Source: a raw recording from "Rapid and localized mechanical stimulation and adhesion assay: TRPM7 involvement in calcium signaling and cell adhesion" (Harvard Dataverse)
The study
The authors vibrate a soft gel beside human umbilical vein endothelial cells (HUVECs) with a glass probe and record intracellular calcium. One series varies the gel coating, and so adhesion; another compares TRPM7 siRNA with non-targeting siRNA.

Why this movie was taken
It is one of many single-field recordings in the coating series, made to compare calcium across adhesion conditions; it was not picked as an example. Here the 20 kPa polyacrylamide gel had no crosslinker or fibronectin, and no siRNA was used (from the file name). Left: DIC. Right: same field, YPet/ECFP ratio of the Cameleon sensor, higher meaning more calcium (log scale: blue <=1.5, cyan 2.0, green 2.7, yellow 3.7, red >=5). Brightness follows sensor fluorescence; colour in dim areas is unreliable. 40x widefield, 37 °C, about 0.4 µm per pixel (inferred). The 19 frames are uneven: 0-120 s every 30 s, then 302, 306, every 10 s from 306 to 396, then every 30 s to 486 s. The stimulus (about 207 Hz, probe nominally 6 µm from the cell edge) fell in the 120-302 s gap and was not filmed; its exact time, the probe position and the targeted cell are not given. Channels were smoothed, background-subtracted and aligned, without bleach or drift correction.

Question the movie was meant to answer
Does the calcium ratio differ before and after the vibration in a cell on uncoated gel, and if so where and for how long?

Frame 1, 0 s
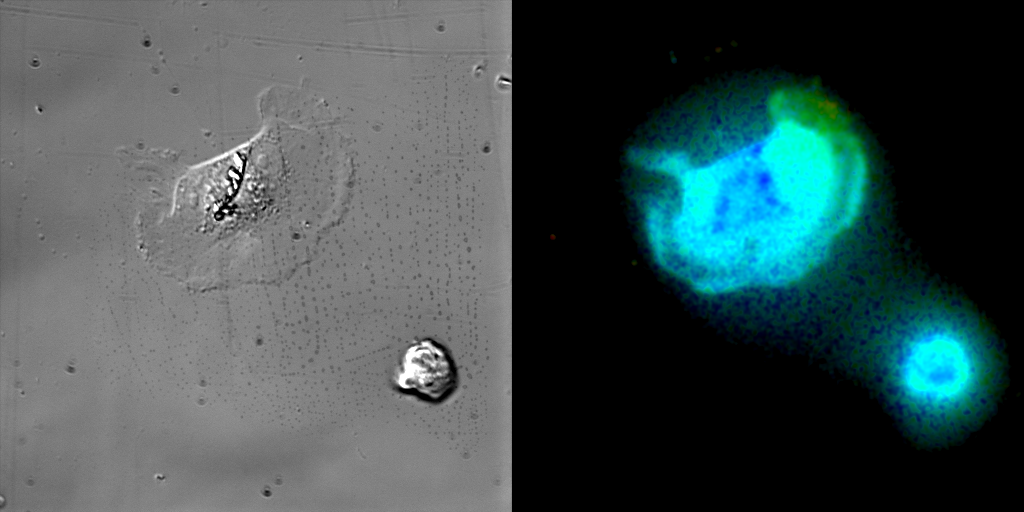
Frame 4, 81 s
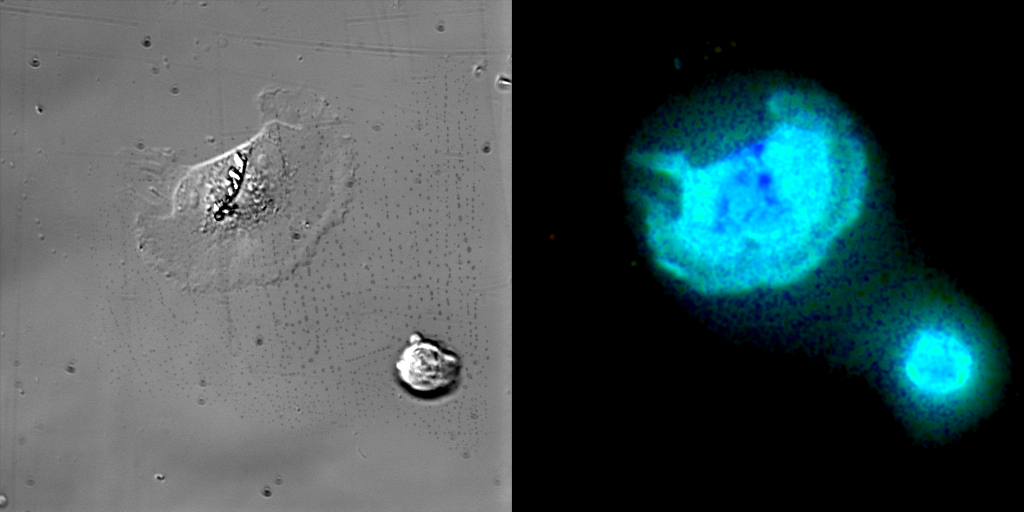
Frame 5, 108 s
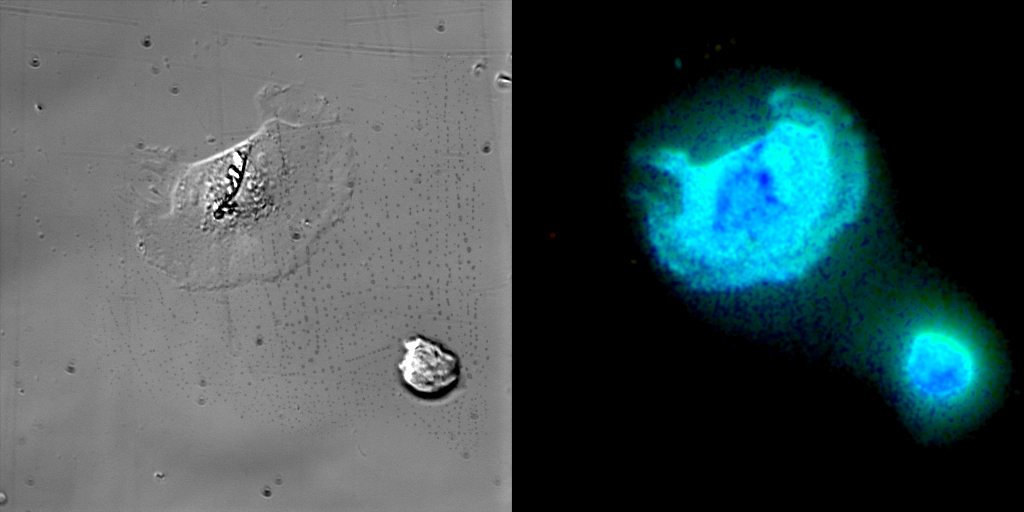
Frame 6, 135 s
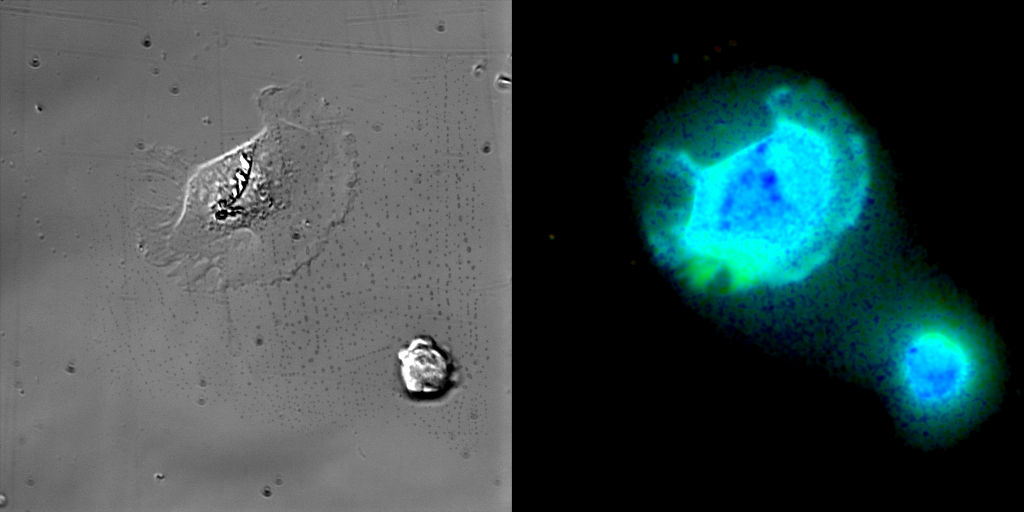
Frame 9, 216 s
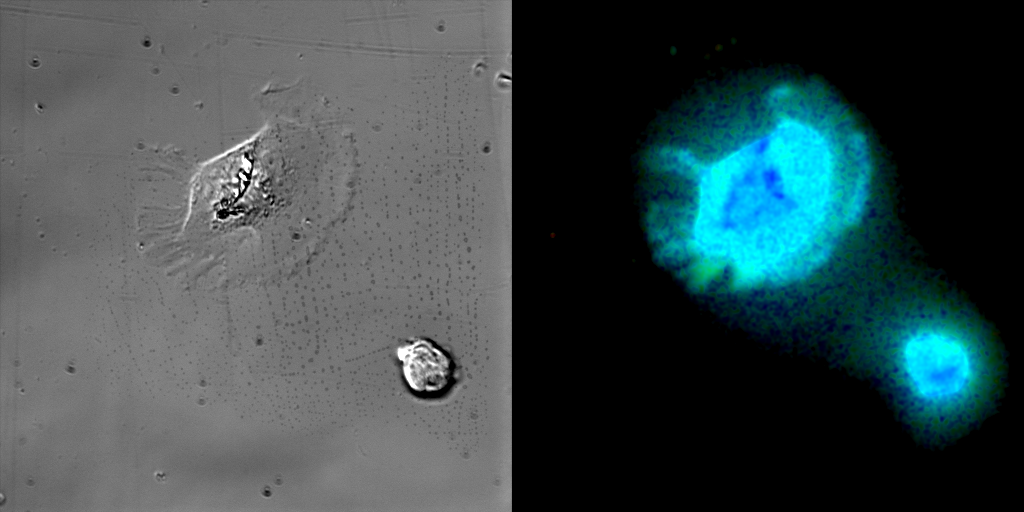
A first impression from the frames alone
The same protrusion carries calcium elevations before and long after the vibration. The frames show a raised ratio in the upper protrusion in frames 1-2, grading into well-labelled lamella and cleared by frame 3. A larger rise occurs at the same end from frame 15, is still high in frame 17 and mostly gone by frame 18. The site stays near resting ratio just after the vibration, when another margin is raised. Adhesion, tension and stretch-activated entry can all make local calcium domains in endothelial cells (established). A fixed site of spontaneous entry or release, in a cell on uncoated gel, is the inference. Only two events are seen and the onset of the first was not recorded.

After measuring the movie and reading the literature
Calcium flares twice at one cell-edge spot
In one of six cells examined, a calcium sensor rose twice at the same small spot on the cell edge, once before a nearby vibration and again at least 80 seconds after filming resumed, while a different edge was the one raised just after the vibration; the cause was not tested.

The test that would best establish calcium and cause could not be run: the YPet and ECFP channels are not separable in this movie, and no unstimulated, calcium-free or channel-blocked recording was available. What follows is two events in one of six cells.

The sensor ratio rises twice at one place on the upper-right margin. It is 2.59 and 2.55 at 0 and 30 s, about 2.0 from 60 to 376 s, 2.86 to 3.15 from 386 to 426 s, and about 2.3 at 456-486 s. Peaks in both events lie within about 7 pixels, except frame 17, where the smoothed maximum shifts 27 pixels. The two margin profiles match best at zero rotation of 24 (r 0.96). The rise reaches bright, unsaturated lamella (1.97 to 2.69), so dim-area colour alone cannot explain it. Ratio decoding, the supplied 1.5-pixel smoothing and per-frame background subtraction could distort amplitude in thin sheet; they are unlikely to make a rise that is confined to one sector, comes and goes, and survives without added smoothing. Drift is below 0.4 pixel and there is no mirror rim. No projection or frame averaging is described for these single-plane frames; the uneven sampling hides the onset of event 1 and everything from 120 to 302 s.

Just after the vibration this site is at rest and the lower-left margin is raised, so lower left is the likelier probe side, by inference.

Recurrence is absent in 5 of 5 other movies, two of them weak negatives. One fully coated cell has a single late rise far from its stimulated margin. Low adhesion is therefore unsupported as the reason. Tension is too: the sheet withdraws in event 2 but not event 1, neighbouring sectors also shrink, and the larger withdrawal on the left shows no rise.

An intrinsic hot spot is the best account, because event 1 precedes the stimulus. A delayed effect of vibration on an already active site remains open for event 2.

The paper's score takes the maximum over baseline in one disc near the probe. A disc at the upper focus would score 0.41, wholly from the late event; one at lower left scores 0.17. Which disc was used is unknown.

The nearest opened paper, PMC4421034, already describes local edge calcium pulses, and fixed-site endothelial signals are in PMC10706333. What is left is a clear single instance, before and after a probe stimulus, with its cause untested.

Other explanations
1. Event 2 is a delayed effect of the vibration or of later detachment, at a site that was already active: about 20%. For: it follows the stimulus; 1 of 5 other cells has a late remote rise after stimulation. Against: no travelling rise seen between the margins; at least 84 s after imaging resumed. Not excluded.

2. Two unrelated events coinciding by chance: about 5%. Against: a 6-20 px arc is 1.4-5% of the margin; best of 24 rotations. For: only two events, and thin sheet attracts apparent peaks.

3. Imaging or processing artefact: about 5%. For: the peak is in dim sheet; channels cannot be separated. Against: unsaturated bright lamella rises, the rise survives without added smoothing, and there is no mirror rim or drift.

4. Event 1 caused by set-up, light onset or an unlogged probe approach: about 5%. Against: 0 of 5 other movies begin with a raised patch. A mishap in this field is not excluded.

5. Probe actually at the upper right: included in rival 1; that site is at rest in the first nine post-stimulus frames. Probe position is not logged.

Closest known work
NEAREST: PMC4421034 (opened in passages; review): pulsatile local Ca2+ signals at the lamellipodium-lamella junction of migrating cells drive retraction-adhesion cycles, attributed to RTK-PLC-IP3 release with TRP input; endothelial leader cells are listed. Same: local edge pulses. Differs: mechanism tested there, not here. What is left as new: only that two events tens of seconds long shared a site across several minutes, before and after a probe stimulus, in one HUVEC on uncoated gel.

PMC10706333 (opened in passages; review): endothelial Ca2+ pulsars recur spontaneously at fixed sites, in native endothelium at myoendothelial projections (about 14 um2, 0.08 Hz). Same: fixed-site recurrence. Differs: cultured isolated cell, larger and slower.

PMC6685976 (opened in passages): traction forces evoke local Piezo1 Ca2+ flickers with no external force. Same: local, no applied force. Differs: TIRF flickers in other cells, with the channel identified.

PMC3203865 (opened in passages): same sensor, HUVEC gel vibration; local and global stimulus responses. No recurrent off-site event in the passages read.

PMC11378911 (opened in passages): minute-scale edge cycles and excitable Rho in HT-HUVEC; Rho, not calcium, in the passages read.

From memory only, untested: Isshiki et al., endothelial Ca2+ waves starting at fixed caveolin-rich edges; searches had run out.

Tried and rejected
- Drift, alignment rim, dim-pixel and smoothing artefacts: tested, not sufficient.
- Separate YPet and ECFP traces: cannot be run; an estimate assuming brightness is the channel sum is not used as evidence.
- Protrusion-withdrawal link: in 1 of 2 events, not confined to the focus sector, and a larger withdrawal elsewhere has no rise. Dropped as support.
- Start-of-recording rise as routine: 0 of 5 others.
- Uncoated-gel specificity: not supported; 0 of 3 other uncoated cells recur, and the only late remote rise is on full coating.
- DIC frame-to-frame change: confounded by background steps, not used.

